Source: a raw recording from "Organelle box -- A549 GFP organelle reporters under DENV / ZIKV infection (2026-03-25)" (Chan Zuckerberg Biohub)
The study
Live A549 human lung adenocarcinoma cells, each well carrying one GFP-tagged organelle marker, were imaged in 3D every 6 h on a spinning-disk confocal in dengue-infected, Zika-infected and two uninfected wells.

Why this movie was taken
It is one of 9 fields from the dengue well (C1) with this marker, part of a systematic collection for comparing organelles and cell shape across conditions; it was not chosen for what it shows. Left: GFP-tagged NPM1, a nucleolus marker, in grey (maximum projection that may not span the whole cell depth; gamma 0.7, bright parts can saturate). Right: label-free phase of the same field, one plane. 0.353 µm per pixel. Only 4 frames, at 0, 6, 12 and 18 h after the first; filming began a few hours after virus was added, exact delay and dose not given. No channel reports which cells are infected. Cells can move, divide or detach unseen between frames. Bleaching, drift and focus are uncorrected. Contrast is fixed across this marker's movies; fields of one well may overlap and are not independent replicates.

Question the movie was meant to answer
In a dengue-exposed well, do the NPM1-GFP signal, its distribution, or the cells' number and appearance in phase change over 18 h, and how does this compare with Zika and uninfected wells?

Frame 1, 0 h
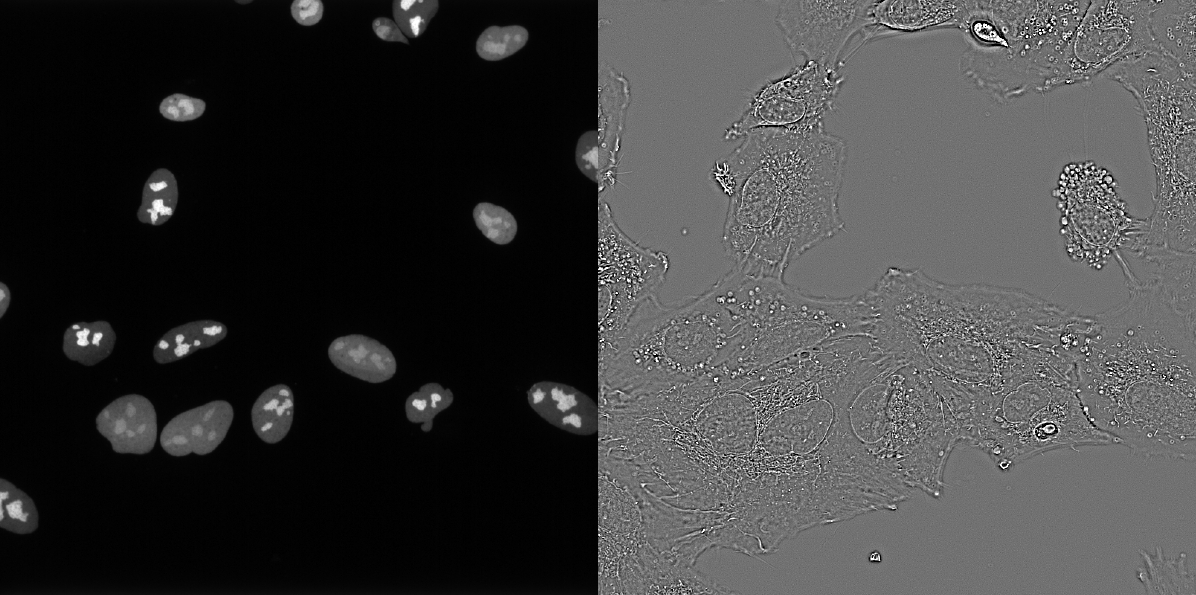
NPM1 is concentrated in the nucleoli of these A549 cells, where, from other work, its pentamers bind rRNA and ribosomal proteins to help form the liquid-like outer layer in which ribosome subunits are assembled [PMC4786410]. NPM1 also exchanges with the nucleoplasm and spreads into it under nucleolar stress [PMC5133708], so its partition can report that stress. Dengue copies its RNA on ER membranes in the cytoplasm, but its capsid protein enters nuclei [PMC8709865]; the experiment asks whether exposure changes the nucleolus or the cells.

Most cells here are flat, spread and attached, in an incomplete sheet with open gaps. Many nuclei hold several compact, irregularly lobed nucleoli over dim nucleoplasm, the usual look of active nucleoli. About seven of the 17 clearly visible nuclei, including two large neighbours and the one in the central cell, carry more NPM1 in the nucleoplasm, with nucleoli only about twice as bright. That could mean stress, cell-cycle stage or different tagged-protein levels; uninfected wells of this experiment also contain such nuclei, so dengue need not be the cause. One nucleus bears a small bud, a shape also common in cancer cells. One isolated cell is contracted and covered in blebs. Its nucleus is intact, with the same weak nucleolar contrast, so it may be stressed or only loosely spread; cells in an uninfected well bleb in the same way. A small refractile body carrying NPM1 beside the upper sheet is probably a remnant of an earlier death.

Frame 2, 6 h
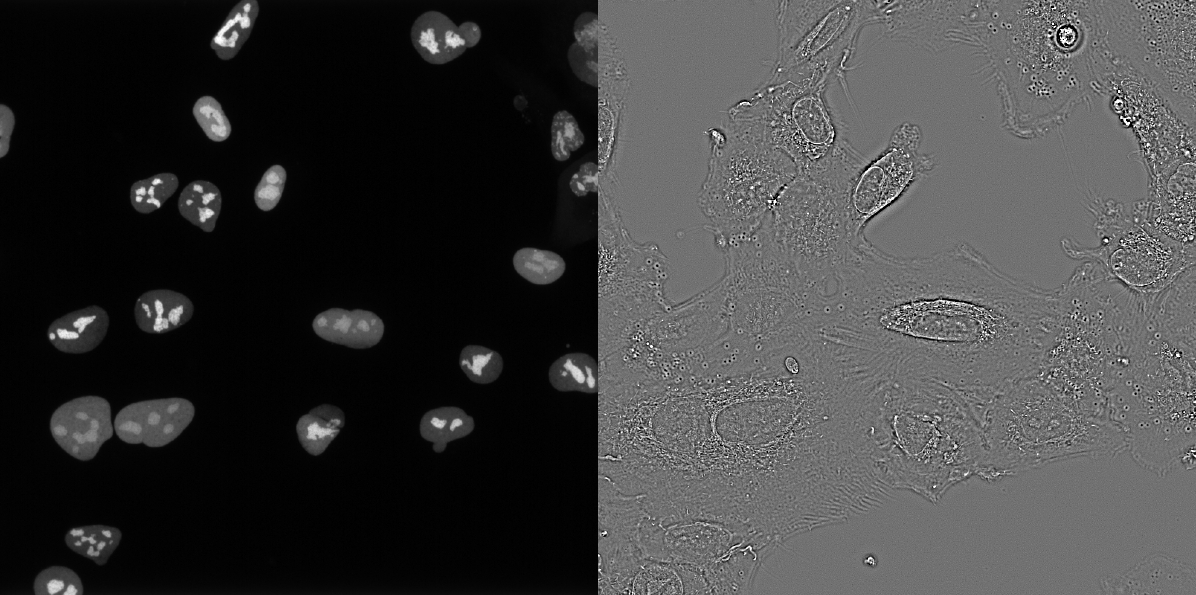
These A549 cells keep migrating and dividing, with no field-wide loss of NPM1 from nucleoli. Where one nucleus with lobed nucleoli lay in the upper sheet, two smaller neighbours with the same bright nucleoli and dim nucleoplasm now sit in adjoining cells. They are probably daughters that rebuilt nucleoli after an unseen mitosis, although migration could also have paired them.

Two further neighbours at the edge of the field carry faint NPM1 in the cytoplasm, clearest in the lower one, while their nuclei hold dim, granular, many-part nucleoli. They are probably another pair just out of mitosis, still importing NPM1 and reassembling nucleoli: close pairs with the same look occur in this experiment's uninfected wells. A leaking nuclear envelope is the alternative.

The two large neighbouring nuclei and the central one keep their high nucleoplasmic NPM1, as the budded nucleus keeps its bud. Six hours of persistence makes a brief cell-cycle state less likely and favours lasting differences in expression or physiology. The central cell now has a dense granular zone around its nucleus; organelle rearrangement or local thickening could explain it, and infection is only one possible cause.

The blebbed cell has probably re-spread against its neighbours: a nucleus with the same high nucleoplasmic NPM1 and weak nucleolar contrast now lies nearby in a flatter cell. Its blebbing was therefore reversible rather than the start of death.

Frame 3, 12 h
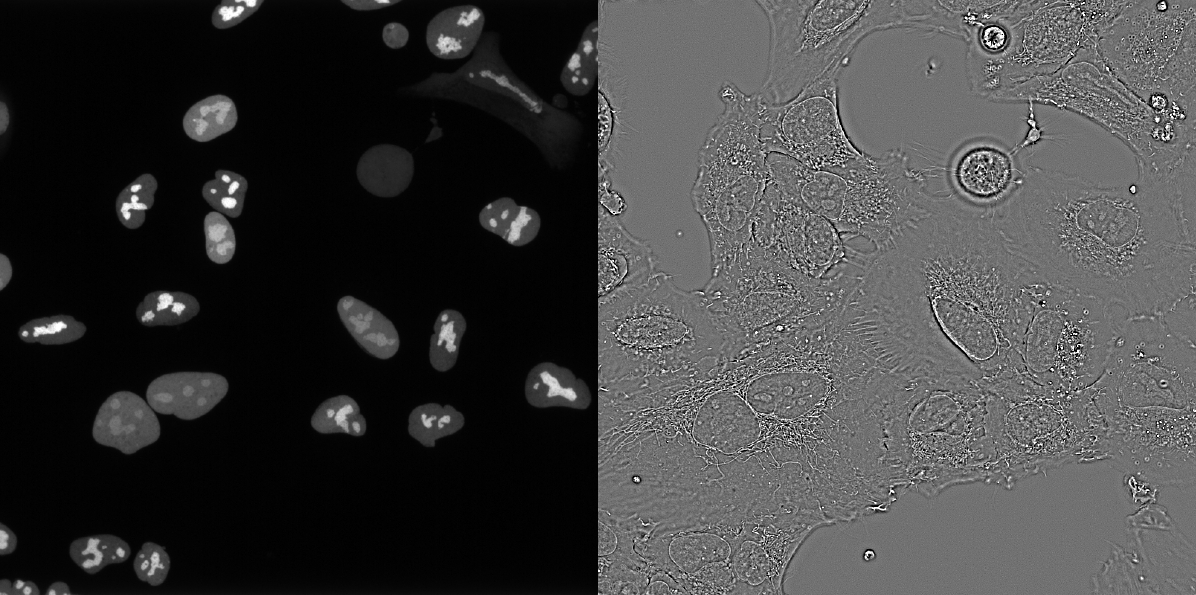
One cell beside the gap has probably entered mitosis: it has rounded up to about 17 µm across, thin fibres tether it to the substrate, and NPM1 fills it evenly with no nucleoli. In other cells, NPM1 disperses in mitosis as nucleoli disassemble, with some coating the chromosomes [PMC4032110]; no such coat is resolved here, so early death or detachment stays possible, though no fragmentation is visible. It could be the formerly blebbed cell, because the nucleus now nearest that cell's place has much stronger nucleoli.

Among attached cells, most keep bright nucleoli. The probable daughters have moved apart, and in a nucleus at the left, two elongated nucleoli have become one bar, probably by liquid-like fusion. The paired large nuclei, perhaps in one binucleate cell given their shared perinuclear network, now have smaller, rounder nucleoli that are 10–15% fainter than at 6 h. Other nuclei did not fade as a group, so bleaching is a poor explanation. Their nucleoplasm dimmed slightly too, so NPM1 has not simply moved out of the nucleoli; reduced rRNA synthesis, less tagged protein or a flatter nucleus would fit.

One spread, elongated cell carries NPM1 throughout its cytoplasm, about as bright as around the narrow nucleolar streak, suggesting leakage from the nucleus or failed retention. It lies where a cell with faint cytoplasmic NPM1 was 6 h earlier and may be the same cell. It looks unlike the rounded cell. Uninfected wells also contain cells with cytoplasmic NPM1, so this need not be a dengue response.

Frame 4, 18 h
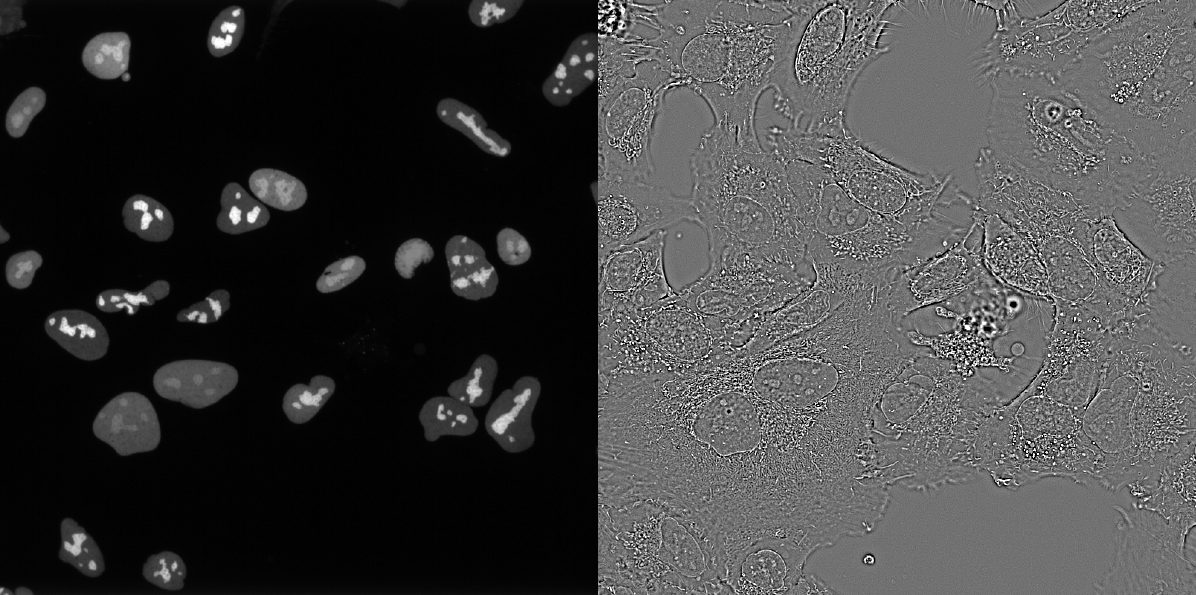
A cell has died or disintegrated near where the central cell lay, leaving a shrunken, granular, blebbed remnant with only faint NPM1 specks and a gap in the sheet. The central cell is the likeliest candidate, but its death is not certain. Three smaller nuclei with high nucleoplasmic NPM1 now lie above the remnant, so that cell could have divided instead. Some could equally be daughters of the rounded cell, which is gone. One is crescent-shaped, grainy and lacks distinct nucleoli. Nuclear damage or deformation would fit; very recent mitotic exit fits less well, because its cytoplasm holds no visible NPM1, unlike probable newly divided pairs in the uninfected wells.

On the left, two lobed, irregular nuclei with bright nucleoli lie where one oval nucleus was, probably after another unseen division, though a neighbour could have moved in.

Where the elongated cell had leaked NPM1, a similarly oriented nucleus now holds a long nucleolar bar and a dark surrounding cytoplasm. If it is the same cell, NPM1 retention recovered, as after repair of a ruptured nuclear envelope; in lamin-A/C-deficient fibroblasts the nuclear signal returns with a half-time of about an hour [PMC4962089], well inside the gap between frames.

The paired large nuclei keep small nucleoli that are now about a fifth dimmer than at 0 h. Their nucleoplasm is about an eighth dimmer as well, so this is not a clear release of NPM1 from nucleoli. Most other nuclei retain bright nucleoli, so this field shows no uniform nucleolar response. An uninfected well also contains a contracted cell without visible nucleoli at this time, so one death cannot be linked to dengue without infection status.

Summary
NPM1 gathers in nucleoli by binding rRNA and ribosomal proteins, so its split between nucleolus and nucleoplasm reports, indirectly, on ribosome production. These A549 cells stayed active throughout. They migrated and probably divided, and visible nuclei rose from roughly 18 at 0 h to 27 at 18 h, though cells also cross the field edges. A blebbed cell at 0 h had probably re-spread by 6 h. By then two similar nuclei lay where one had been, and another neighbouring pair, with granular nucleoli and faint cytoplasmic NPM1, looked newly divided. At 12 h a rounded cell with evenly dispersed NPM1 was probably mitotic, while an elongated neighbour carried NPM1 through its cytoplasm. By 18 h a similarly placed nucleus had a dark surround, so retention may have recovered. A shrunken remnant then lay near the earlier central cell, the likeliest but unproven victim. Most nuclei kept bright nucleoli whose shapes shifted between frames, probably through fusion, nuclear deformation and cell turnover. In two large neighbouring nuclei the nucleoli dimmed by about a fifth and the nucleoplasm by about an eighth.

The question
This movie answers it partly. Most cells retain nucleolar NPM1, and I see no progressive field-wide dispersal or loss: nuclei with weak nucleolar contrast made up 6 of 11 whole nuclei at 0 h and 9 of 23 at 18 h. Individual changes do occur: dimming in the paired nuclei (0–18 h), cytoplasmic NPM1 (6 and 12 h), dispersed NPM1 in the rounded cell (12 h) and one remnant (18 h). Visible nuclei increase, so there is no net cell loss. In the three uninfected fields and one Zika field examined, most nuclei likewise kept bright nucleoli to 18 h. Weak-contrast nuclei were fewer there (0–3 per uninfected field, 3–6 in the Zika field) and also few in another dengue field. Their abundance here was already present at 0 h, so it more likely reflects local cell differences than a response over time. Cytoplasmic NPM1, probable newborn pairs and blebbed cells also occur in uninfected wells, so none is specific to dengue. A small or infected-cell-only effect cannot be excluded: infection is unmarked, there is no pre-infection frame, fields are few, and saturation limits intensity claims.

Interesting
1. The large paired nuclei probably share one cell that failed cytokinesis. At about 350–390 µm² each they are nearly twice the usual nuclear area here, and their weak nucleoli could mean low rRNA synthesis or polyploid, senescent-like physiology. Because nucleolus and nucleoplasm dim together while other nuclei do not, dilution or less tagged protein is as likely as nucleolar stress. I am moderately sure they share a cell, and unsure of the cause. Membrane and DNA staining, EU labelling of new RNA and p21 staining would test this.

2. Cytoplasmic NPM1 at 6 and 12 h may have two origins. The 6 h pair, with granular nucleoli, resembles newly divided cells; the elongated 12 h cell, with one compact nucleolus, looks more like nuclear-envelope rupture and repair. Confidence is low because identity across six hours is uncertain. Imaging every few minutes with an NLS reporter, then staining for BAF, would separate these.

3. A small, refractile body near the upper sheet appears to carry NPM1 at 0, 6 and 12 h, so what looks like a nuclear bud at 6 h may be a dead cell or fragment lying over a living one. That would place some death before filming. Confidence is moderate; z-stacks, annexin V, caspase-3 and dengue-antigen staining would test its nature and any link to infection.

